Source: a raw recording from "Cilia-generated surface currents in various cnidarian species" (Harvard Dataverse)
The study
Live cnidarians from many groups (corals, anemones, corallimorpharians, zoanthids, octocorals, hydrozoans, jellyfish and others) were filmed after a concentrated suspension of fluorescent beads was applied, to trace any water movement along the body surface and compare species. There are usually three specimens or colonies per species, with no recorded treatments or controls.

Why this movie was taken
It is one recording of Zoanthus sociatus, specimen #2, a zoanthid (colonial polyps, each with an oral disc fringed by tentacles). It comes from the authors' Imaris file and is probably another take or time segment than the deposited videos. Magnified colour-camera view under red fluorescence lighting; beads (63-75 µm; size and lighting inferred) are bright dots, clumps or defocused discs. Cilia are not labelled, and tissue tints depend on lighting. About 13 µm/pixel (inferred). 333 frames, 0.2 s apart, 0 to 66.4 s of an 87 s sequence (frame rate unverified); one frame in 3 kept, dark margins cropped. When beads were applied and the animal's orientation are not recorded. Beads can also move by sinking, leftover flow or the animal's own movements, and can stick in mucus; whole-view shifts or focus changes may come from the operator.

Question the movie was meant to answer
Do beads move along the surface of this polyp, and if so, where, in what direction and how fast?

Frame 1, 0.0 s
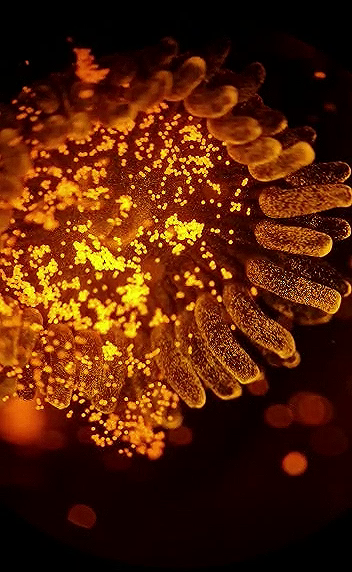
This is an open Zoanthus sociatus polyp, whose flat oral disc, with the mouth normally near its centre, is ringed by short, blunt tentacles in what look like two alternating rows. In zoanthids and other anthozoans, ciliated epidermis and mucus cover such surfaces. Beating cilia can carry particles toward the mouth for feeding or outward over the margin for cleaning, while muscles and internal fluid pressure set the polyp's posture. The beads test whether this polyp moves surface water and in which direction. Cilia are unlabelled, so bead paths must stand in for them.

The polyp is expanded, with tentacles extended and splayed around much of the margin, so it is not in the closed, defensive state. Fine speckling within the tentacles probably comes from symbiotic algae, which this species hosts, though the label-free tissue signal cannot prove it. The disc already carries a heavy, uneven bead load. Single beads are scattered across it, and dense clumps may be held by mucus or may simply have stuck together. Beads also lie over some tentacles, and one cluster extends beyond their tips, which could be outward export or just where beads landed. A single frame cannot show transport, and the mouth is not clearly identifiable beneath the load.

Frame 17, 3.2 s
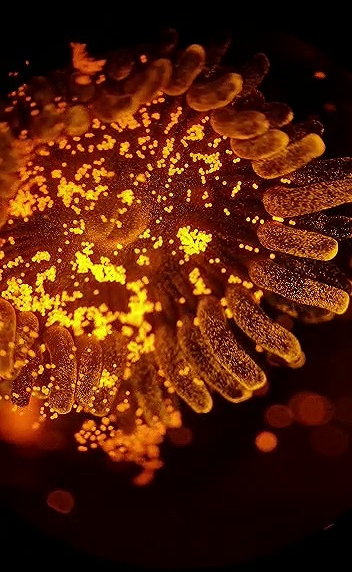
The polyp is moving beads outward from the centre of its oral disc, which fits ciliary cleaning better than transport toward the mouth. Bare tissue opens around an oval, lip-like mound that is probably the mouth, hidden under the load at the start. Beads on the tentacle-rich side line up radially and reach the tentacle bases and the gaps between them. The fastest, leaving the outer disc near the lower margin, cover 0.2-0.3 mm/s, but a typical disc bead creeps at only about 0.03 mm/s.

Not everything moves outward. Over several lower tentacles many beads slide obliquely back toward the disc at 0.1-0.3 mm/s while the tentacles beneath keep their place, so the thinning there is not simple export; these beads probably hang in an overlying current. Two free, blurred beads below the polyp drift on a similar heading. The crown also widens by about 5% while blurred background objects stay put, so the polyp probably relaxes or inflates. That is far too little for the fast beads, but it could account for much of the slow ones' creep. Sinking off the rim could also help.

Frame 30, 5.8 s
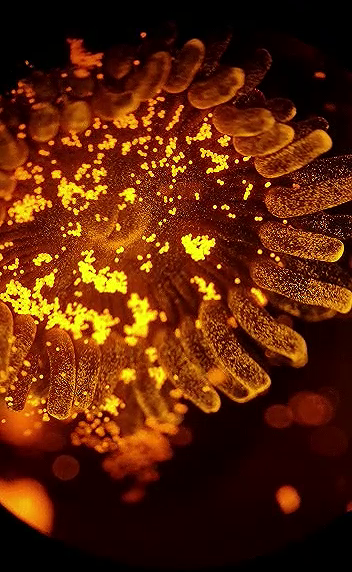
The polyp keeps moving beads off its disc, fastest near and beyond the tentacle bases. Near the lower margin, aggregates over the tentacles travel 0.4-0.5 mm toward the tips in 2.6 s, 0.15-0.2 mm/s, and single beads running from the outer disc into gaps reach 0.2-0.25 mm/s. A trailing piece pulls away from the main disc clump and breaks in two. The large clump beside the mouth creeps at about 0.04 mm/s, partly because the expanding tissue carries it. Perhaps mucus or close packing holds disc clumps back, while tentacle cilia, helped by sinking, draw pieces away.

At the opposite margin, a single bead passes beyond the crown at about 0.2 mm/s and slows below 0.1 mm/s as it leaves. Opposed exits weaken sinking or uniform drift as the sole explanation. Free, defocused particles below still approach the polyp, perhaps in a return flow or leftover current. Exported beads gather beyond the lower tips rather than dispersing, suggesting, without proving, that mucus binds them.

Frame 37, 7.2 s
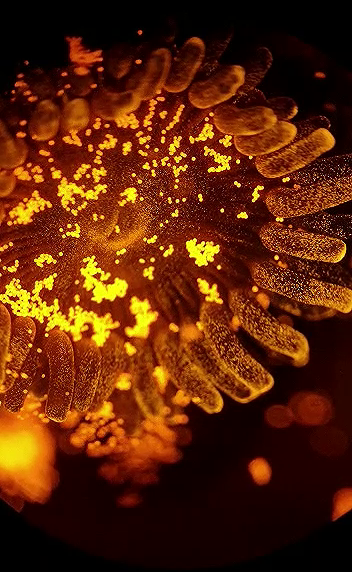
The polyp is exporting beads against the motion of the water in front of it, which strengthens the case for ciliary transport close to its surface. One defocused particle crosses in front of the lower tentacles toward the disc at an apparent 0.5 mm/s. Other free particles and a large bead mass outside the crown also approach. Meanwhile, beads beneath this path move outward, several over the lower tentacles at 0.2-0.28 mm/s, and the large clump beside the mouth advances at about 0.06 mm/s, only partly explained by further crown spreading. The inward water could be replacing what the surface pushes out, but leftover current could do the same. That drift could also help beads leave at the opposite margin, so that exit is weaker evidence than I suggested.

Over a lower tentacle, the two pieces I described as breaking apart close up again, as the trailing one travels at about 0.2 mm/s while the leading one nearly stalls. Export is therefore uneven, perhaps because mucus snags aggregates near the tips.

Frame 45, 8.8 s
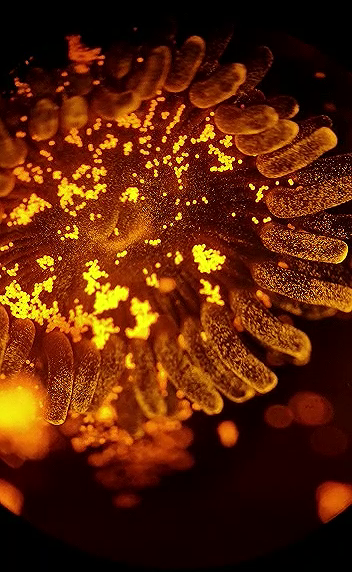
The polyp clears some single beads much faster than its packed clumps, carrying them along the tentacles. Near the lower margin two beads run toward the tips at nearly 0.25 mm/s, one of them having sped up from about 0.05 mm/s near the tentacle base. Speed still varies: two others, on tentacles closer to the clump, make only about 0.1 mm/s. The clump beside the mouth advances at about 0.07 mm/s, and a bright aggregate lodged between tentacles barely moves. Single beads probably ride the ciliary layer with little drag, whereas mucus and neighbouring beads may tether aggregates.

The inward-moving particle noted earlier now passes over the disc at about 0.4 mm/s, close to the outward-moving clump. This opposition makes bulk flow a poor explanation for export here, though its height is unknown. The large bead mass outside the crown drifts inward too and begins to hide the tentacles there, so beads vanishing behind it are not necessarily cleared. Crown spreading is only tens of micrometres, far too little to carry the fast beads.

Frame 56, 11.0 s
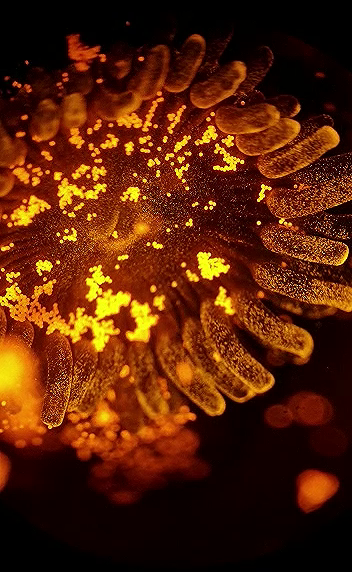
The polyp's disc keeps pushing beads outward beneath a sustained inward stream. The free particle noted earlier reaches the lip-like mound at an apparent 0.35 mm/s, slightly slower than before, and a second crosses the lower tentacles on a similar course at about 0.45 mm/s. The first also looks smaller and brighter, perhaps because it is descending toward the focal plane. Surface cilia driving water outward could draw replacement water down to the centre. Leftover current remains possible, and would be favoured if particles swept straight past the mouth.

Export stays patchy. An aggregate at the lower tentacle bases advances at about 0.1 mm/s, while the clump beside the mouth manages only 0.05 mm/s. Tissue next to that clump shifts by less than a tenth as much, so crown spreading no longer explains its creep. The bead riding a lower tentacle travels at about 0.2 mm/s, then nearly stops partway along, where two tentacles meet. Single beads are therefore not always cleared faster; mucus or contact between neighbouring tentacles may have snagged this one.

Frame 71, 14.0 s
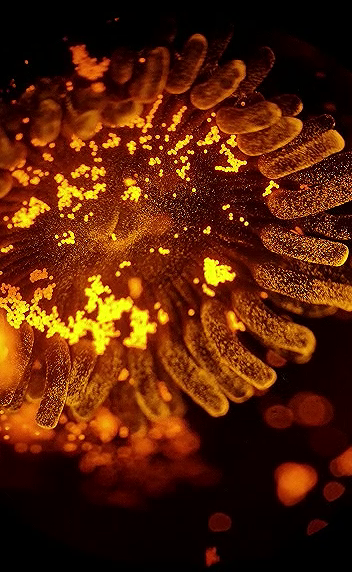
The polyp keeps exporting beads while the stream above its disc appears to bring at least one particle down to the surface. The first free particle passes beside the probable mouth, slowing from nearly 0.3 to about 0.15 mm/s and becoming sharper, as expected if it is sinking toward the disc and into slower or opposing water. The second follows at a steady 0.43 mm/s or so. Beneath that stream, a single bead still runs outward at about 0.14 mm/s, having moved at only about 0.05 mm/s when it was nearer the mouth, so surface cilia remain the best explanation on this side.

At the lower tentacle bases, an aggregate stretches and dims as it enters the gap between two tentacles at about 0.12 mm/s. These gaps probably act as exit channels. The bead I called snagged soon vanished there, so it may have slipped between tentacles instead.

At the far margin, one tentacle flexes within about half a second and jerks the bead mass beside it, probably by muscle contraction; whether beads triggered it is unknown.

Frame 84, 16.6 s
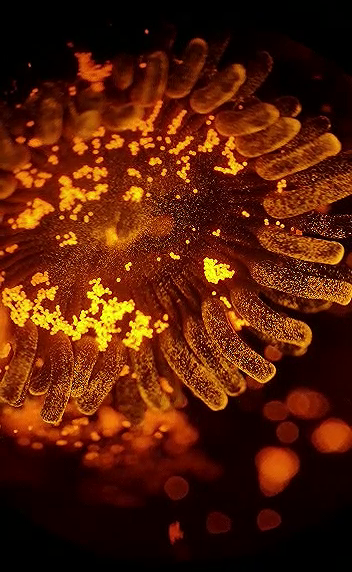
The polyp is feeding beads into the gaps between its tentacles, which supports these gaps as exit channels. Three single beads travel in file from the outer disc into one gap, the leader at a steady 0.18 mm/s; near the mouth, earlier, it made only about 0.03 mm/s. On the lower side another bead runs at about 0.15 mm/s between tentacles and vanishes there. The large clump beside the mouth stalls while two small groups that started nearer the mouth overtake it and head for a gap at about 0.1 mm/s. Small groups thus pass a clump that is held, perhaps by mucus or its own bulk.

Overhead, the first free particle comes to rest among surface beads just beyond the mouth. The second crosses the disc at about 0.33 mm/s and slows to about 0.2 mm/s over the probable mouth. Water therefore probably descends there. Outside the crown, free beads approach at anything from under 0.1 to about 0.25 mm/s, so the inflow is probably layered by height.

The inward shift of the tentacle tips is a refocus, which also shrinks the image; it is not contraction.

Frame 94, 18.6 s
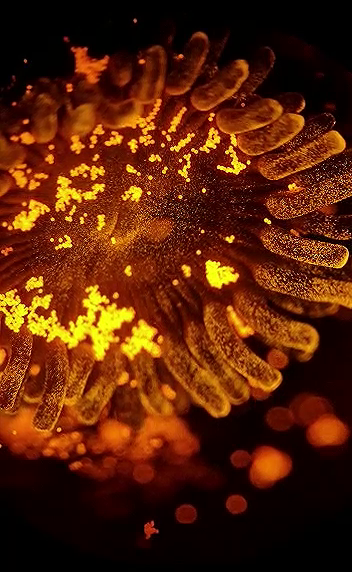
The polyp keeps drawing small beads into the gaps between its tentacles. The file of single beads vanishes into its gap and a straggler follows at about 0.15 mm/s, so that channel is used repeatedly. In the neighbouring gap, the two small groups catch up with an aggregate that barely moves, making a continuous streak; a gap can probably trap beads where mucus snags them. The large clumps and the tentacle tips all seem to shift outward together, but the view is being refocused again, which enlarges the whole image by about 4%, so this shows neither crown spreading nor clump export.

The second free particle slides across the probable mouth, slowing to about 0.12 mm/s, and resolves into a short group of beads just beyond it. The refocus helps it sharpen, but its slowing fits the descent already seen in the first particle. It is not drawn into the mouth. Outside the lower margin, free beads approach at roughly 0.15-0.2 mm/s, and some seem to slip behind tentacle tips. The inflow therefore does not all feed the disc, which keeps a broader leftover current plausible.

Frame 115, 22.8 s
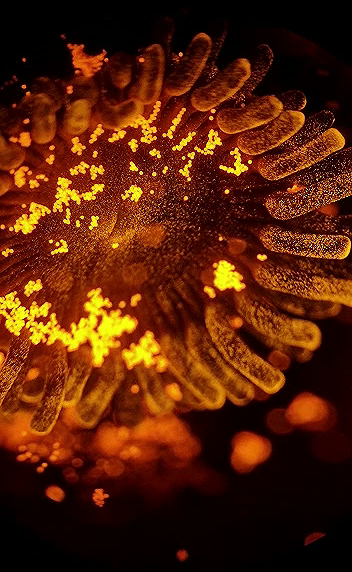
The polyp keeps sorting its load, as single beads and pairs run off the disc while packed masses creep. One bead passes the clump beside the mouth at about 0.2 mm/s and vanishes between the lower tentacle bases, and a pair beside it averages 0.09 mm/s. The clump itself makes only 0.03 mm/s. Another bead catches up with the rear of the large lower mass, whose leading fragment advances at about 0.05 mm/s and begins to separate. Drag and mucus probably hold these masses while cilia pull at their edges.

The streak I suggested was trapped in a gap shortens to one blob as its outer part disappears, so the gap can pass beads downward, below the tentacles. A bead on the probable mouth barely moves, with no visible swallowing or export. The group that came down beyond the mouth has settled: it now creeps with the other disc beads at only 0.02-0.03 mm/s, so the stream is adding to the load the disc must clear.

Inflow continues at 0.2-0.3 mm/s for free beads but under 0.1 mm/s for large blobs. One bead disappears at the lower tentacle tips, probably beneath the crown, while another blurred particle crosses above onto the disc, so water apparently approaches at several heights.

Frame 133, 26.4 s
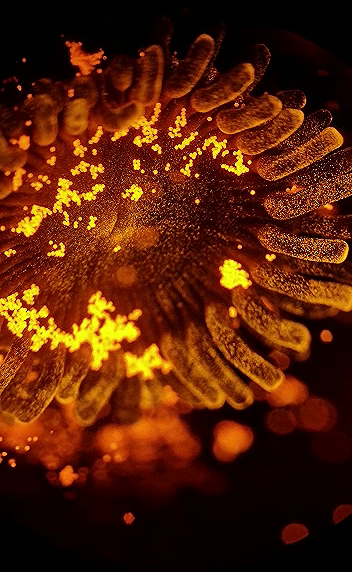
The polyp's outward transport now appears faster toward the disc margin. On one side, a single bead between mouth and margin creeps at about 0.04 mm/s, while another near the tentacle bases moves at about 0.07 mm/s. The pair below the large clump enters a gap at about 0.12 mm/s, while the clump makes only 0.02 mm/s. Position therefore matters as well as clumping, perhaps because cilia push harder near the margin or mucus holds the inner beads.

The two routes both continue: a bead leaves over a lower tentacle tip at roughly 0.2 mm/s, while another, deep in the pair's gap, stays put and dims. A nearby tentacle tip pulls back about 0.1 mm just after a bead emerges beside it, probably by muscle contraction; contact is a possible trigger, not a demonstrated one.

Two blurred particles pass beside the mouth toward the opposite side at a steady 0.4 mm/s or so. Unlike the two that came down there, these do not slow, so the stream probably descends only in its lower layers, with a through-current above. The crown no longer widens and is narrowing very slightly.

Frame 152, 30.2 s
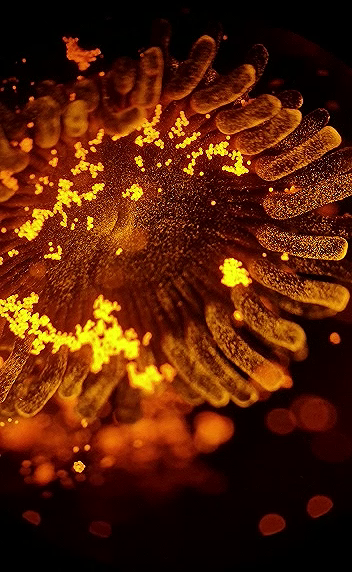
The polyp's disc accelerates beads as they travel outward, better evidence for a position effect than comparing different beads. The single bead between mouth and margin goes from about 0.04 to 0.055 mm/s, after only about 0.02 mm/s when it lay closer to the mouth, probably as it enters stronger ciliary flow or thinner mucus. Nearer the rim, a single bead covers 0.09 mm/s behind a pair that moves at about 0.055 mm/s between tentacles. The crown meanwhile narrows by about 1%, so tissue spreading cannot be carrying beads outward. The large clump stalls. Its earlier creep was helped by tissue spreading only at first; later it moved over nearly still tissue, so its stalling now is probably local grip or drag. The lower mass still sheds: its leading fragment advances at about 0.07 mm/s and a small piece detaches from its edge.

Free beads keep approaching at 0.1-0.25 mm/s, and a large blurred one reaches a lower tentacle tip. Beyond the opposite crown, a bead follows this same heading rather than a radial one, suggesting that drift takes over once beads leave the surface. A bead on the probable mouth barely moves, with no visible swallowing.

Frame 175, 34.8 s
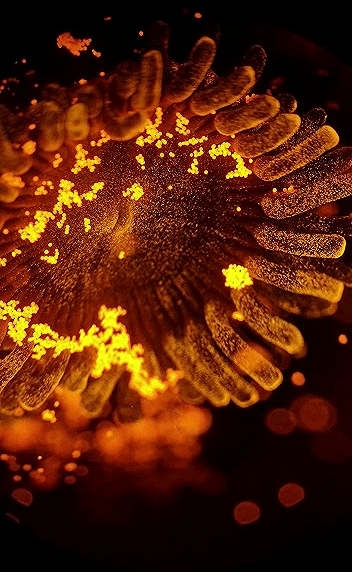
The polyp uses one exit channel repeatedly: a pair of beads disappears partway along the gap between two tentacles, and the bead behind follows at about 0.07 mm/s and disappears at nearly the same place. Surface flow probably carries beads down between the tentacles there. A gap can also hold beads: the pair that entered the neighbouring gap several seconds ago has stopped and lies still. The single bead between mouth and margin speeds up again, from about 0.055 to 0.073 mm/s toward the rim.

The lower mass closes up instead of separating as I suggested: a detached piece runs outward at about 0.1 mm/s and joins the nearly stalled leading fragment, bridging the gap, perhaps because beads or mucus stick together.

A free aggregate approaches the lower crown at about 0.23 mm/s but slows to about 0.08 mm/s near the tips. It may be meeting outward surface flow or sinking into slower water. A blurred particle also slides inward over a tentacle at about 0.05 mm/s. The large clump barely moves and the crown narrows by another 1% or so, so crown spreading cannot explain this export.

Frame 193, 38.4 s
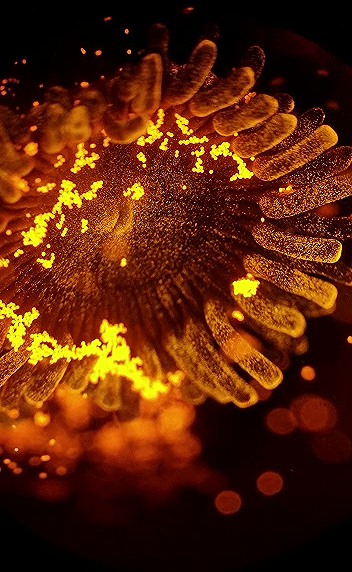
The polyp moves the large clump into its ring of tentacle bases, where it nearly stops. The clump advances at about 0.08 mm/s for 1.8 s, slows sharply, and flattens against the tentacles while a few beads protrude from its edge. Over the same period, one tentacle swings and its neighbour draws in, bringing the two closer around it. Muscular tentacle movement probably helps hold the clump, though a response to contact is unproven.

Single beads again support faster transport near the margin. An inner bead covers about 0.05 mm/s, up from 0.01 mm/s when it lay nearer the mouth, while the bead I have been following outward accelerates from roughly 0.08 to 0.1 mm/s as it nears a gap. On a tentacle, trailing beads close up behind stalled ones, and the bead by the mouth creeps away at about 0.03 mm/s.

Large defocused beads still approach at about 0.08 mm/s, but one or two nearer the crown drift sideways and slightly outward. These opposing paths fit ciliary outflow beneath returning water, or an eddy.

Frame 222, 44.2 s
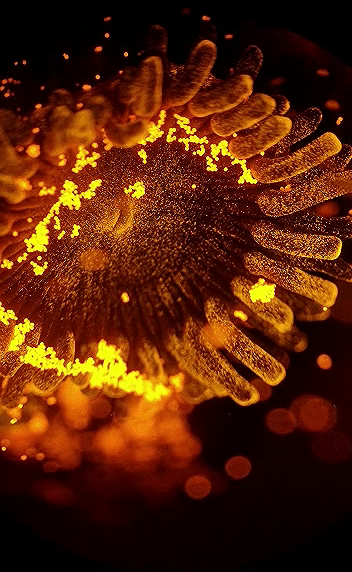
The polyp moves the large clump out onto a tentacle, past the ring of bases where it had nearly stopped. The clump travels about 0.04 mm/s outward while the tentacle beneath it shortens or bends in by roughly 0.15 mm, so tissue spreading is not carrying it. Cilia on the tentacle probably do, though a pair of beads in the gap just below barely advances.

The bead beside the mouth now leaves, speeding up from about 0.03 to 0.09 mm/s and resolving into a pair; perhaps mucus released it into stronger marginal flow. The bead nearing the rim enters its gap at about 0.12 mm/s and vanishes. Transport is still intermittent: another disc bead halts for about 5 s before moving again. The lower mass packs up instead, its rear closing on a stalled front.

A free bead accelerates toward the crown, from about 0.05 to 0.12 mm/s or slightly more. That fits inflow drawn in by the polyp better than fading leftover current. A blurred particle drifts away from the mouth at about 0.05 mm/s, perhaps where the overlying water turns outward.

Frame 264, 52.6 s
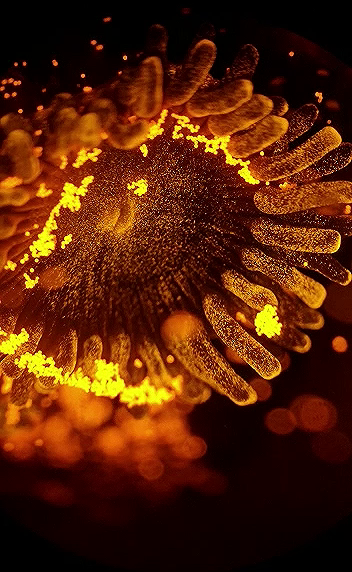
The polyp frees the large clump from one tentacle by combining surface transport with a tentacle contraction. The clump creeps tipward at about 0.05 mm/s. The tentacle beneath it then shortens by roughly 0.3 mm in about 2 s, first carrying the clump back about 0.17 mm. As the tip withdraws further, the clump moves outward past it at about 0.17 mm/s and lies over neighbouring tentacles. Mucus probably gripped it until the muscles pulled the tentacle away; whether the load triggered this is unproven.

Beads on the disc need no such help: the single bead that had halted crosses to the tentacle bases at about 0.11 mm/s, and the pair from beside the mouth enters a gap at about 0.1 mm/s.

One sharp bead instead travels inward over a tentacle at about 0.12 mm/s, slows, and turns slightly outward. Incoming water probably meets the outward surface stream there. Defocused beads beyond the crown still approach at about 0.08 mm/s.

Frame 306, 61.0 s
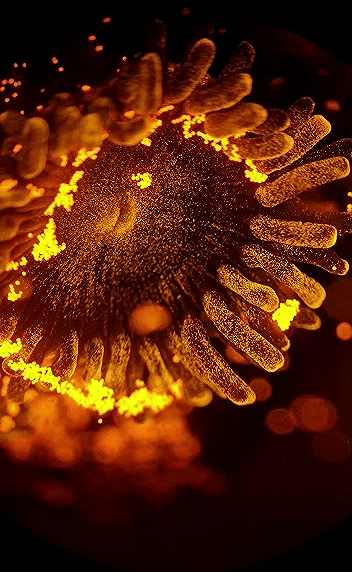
Tentacle contraction again undoes part of the large clump's outward progress. The clump creeps another 0.4 mm or so at about 0.05 mm/s over the neighbouring tentacles. Then one tentacle beneath it shortens by roughly 0.25 mm within about 1.4 s, and the clump is dragged back and sideways by about 0.2 mm in under a second. Mucus probably keeps tying the clump to tissue, so contraction can undo ciliary progress as well as release a load.

Ciliary transport along tentacles gains clearer support: the very bead that had come inward over a tentacle now moves tipward at about 0.05 mm/s while its tentacle barely moves, then stalls near the tip. It has probably dropped from the incoming water onto the outward-moving surface. Disc masses edge outward at only about 0.01-0.02 mm/s, and one beside the mouth splits in two.

Tentacles at the opposite margin also shorten and swing; the cause is unknown. Beyond them, free beads accelerate from about 0.18 to 0.29 mm/s on the same heading as a particle approaching the lower crown, favouring a through-current outside the surface layer.

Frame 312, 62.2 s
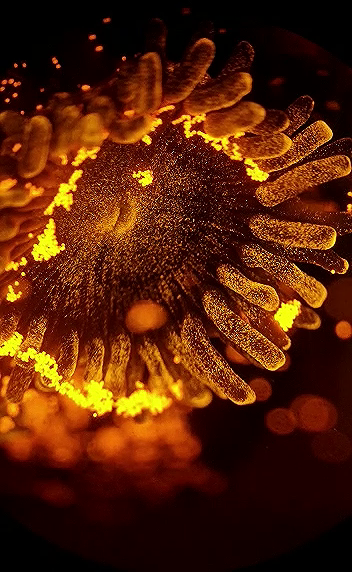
The polyp's tentacles pull part of its lower bead load back toward the disc, so muscular movement again undoes some export. Mostly between about 61.2 and 61.8 s, the near end of the long bead chain shifts inward by 0.1-0.2 mm, arches and closes on a neighbouring clump. Tentacle tissue outside the chain is exposed, and a rounded tip shows beneath it. The chain bends without scattering, which suggests that mucus binds its beads to one another as well as to tissue. The tentacles underneath probably flex or straighten, though the overlap hides which one pulls.

Surface export resumes slowly elsewhere. The large clump edges outward at about 0.02 mm/s after its setback, and the disc mass beyond the mouth moves away at about 0.03 mm/s, although slight tip spreading may contribute.

Just outside the lower mass, a sharp single bead approaches at about 0.1 mm/s, while a blurred blob above the disc drifts at roughly 0.04 mm/s, more sideways than mouthward. Inflow therefore persists outside the crown.

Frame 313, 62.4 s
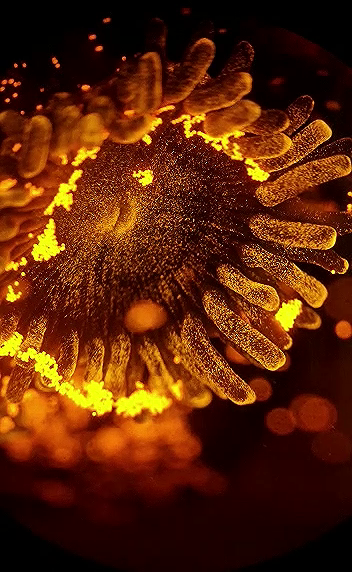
One tentacle at the margin beyond the mouth starts to shorten on its own. Its tip draws in by roughly 0.05 mm within 0.2 s while its base stays put and the adjacent tentacles hold still. This speed and restriction to one tentacle fit local contraction of its longitudinal muscle better than pressure loss across the crown or a focus change, though it may be only the start of a movement or a brief twitch.

Unlike the earlier pulls on the large clump and lower chain, this one leaves the bead string along the tentacle base in place. The string probably rests mainly on the disc rim or neighbouring tentacles, or its mucus link to this tentacle is slack. Bead contact could have triggered the movement, but nothing here shows it.

Elsewhere, this interval is too short to measure slow ciliary export: the large clump shifts by barely a bead radius, and the single bead near another tentacle's tip has hardly moved.

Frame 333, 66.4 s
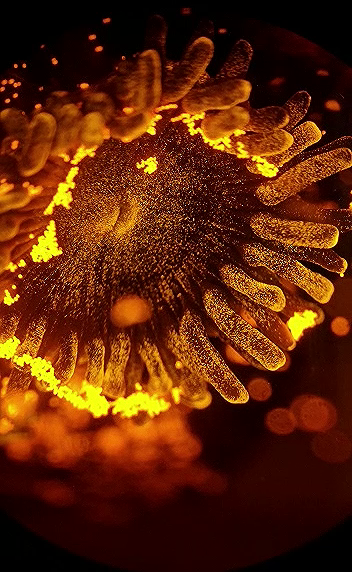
The polyp resumes slow outward transport of its remaining load after the muscle pulls. The large clump advances about 0.2 mm toward the tips at roughly 0.05 mm/s, while the crown as a whole widens far less, so tissue spreading cannot carry it alone. The disc mass beyond the mouth leaves at about 0.04 mm/s, and the single bead I called stalled creeps on toward its tentacle tip at roughly 0.03 mm/s. Cilia probably drag all three through mucus.

The shortening beyond the mouth involves more than one tentacle, so my single-tentacle description was too narrow. At least two tips draw in, the first by about 0.2 mm, mostly within 1 s, and then it largely holds, resembling local contraction with maintained tone. Even so, the end of the bead string beside them edges about 0.1 mm farther into the tentacle bases.

A faint blurred particle crosses above the disc toward the far margin at about 0.4 mm/s, so the overhead stream persists. A larger defocused blob drifts mostly sideways at about 0.045 mm/s, not simply mouthward.

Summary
This polyp clears its oral disc by moving surface beads outward, probably with cilia and mucus, while tentacle muscles redistribute the larger loads. At 0 s beads cover most of the disc. Bare tissue opens around the probable mouth by 3.2 s and widens greatly by 26.4 s. By 66.4 s most remaining beads form a broken ring around the tentacle bases, with a small cluster still near the mouth. Single beads leave along tentacles or through the gaps between them, where several vanish (11-35 s) and some lodge. Clumps creep, stall and merge. The large clump beside the mouth reaches the tentacle bases around 37 s and a tentacle by 44.2 s. Contractions pull it back at about 51 s and 60.5 s, and it advances again by 66.4 s. The crown widens by roughly 10% in the first 14 s, mostly early, helping clumps at first; it then narrows slightly while export continues. Apparent tip shifts at 15.6-19 s are refocusing. Free particles cross above the disc against the surface motion. Two come down just past the mouth (by about 15.6 and 19 s), settle among the disc beads and then creep outward with them.

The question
Yes: beads move along this polyp's surface, mainly radially outward from around the mouth to the rim, then over or between tentacles. If the inferred scale and frame rate hold, moving single beads make about 0.02-0.05 mm/s near the mouth and 0.1-0.25 mm/s near the rim, occasionally 0.3 in the first seconds; clumps make 0.01-0.08 mm/s, with stalls. The overlying stream runs at 0.2-0.5 mm/s. The contrast between 0, 11.0, 26.4 and 66.4 s shows the clearance; 14.0-18.6 s shows individual tracks. Outward motion in several directions, beneath opposing water, makes uniform drift or sinking insufficient. Another recording of this specimen and one of specimen #3 also show beads cleared from the disc toward the tentacle ring. I saw no swallowing. The movie answers location and direction clearly. Bead spacing in clumps supports the scale, but the frame rate, and so absolute speed, is unverified. It cannot prove that cilia are responsible: they are unlabelled, and sinking and leftover current may contribute. In black corals, near-surface ciliary flow averages about 0.27-0.34 mm/s [PMC13319206], so ciliary transport at the speeds here is plausible.

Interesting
First, scattered beads consolidate into cohesive clumps and chains that bend without scattering (61.2-61.8 s). Mucus may package debris, slowing it but keeping it together. Moderately sure; stain mucus, or compare transport after gently dissolving it.

Second, individual tentacles shorten within seconds, sometimes dragging beads back toward the disc (about 51 and 60.5 s). This could be a response to load, or spontaneous movement that interferes with cleaning. Local contraction is fairly certain, its trigger and function are not; compare contraction rates in bead-free, bead-loaded and gently touched tentacles.

Third, single beads accelerate toward the rim. Several followed from near the mouth speed up four- to tenfold, for example from about 0.02 to 0.12 mm/s (22-41 s) and from 0.03 to 0.18 mm/s (0-16 s), and beads repeatedly vanish in the same gaps. Marginal cilia may drive stronger flow, or mucus may hold inner beads, with gaps acting as drains beneath the crown. Acceleration and repeated use are well supported, the mechanism is a guess; image cilia with high-speed video, map flow with small tracers from above and the side, and repeat with beating blocked.

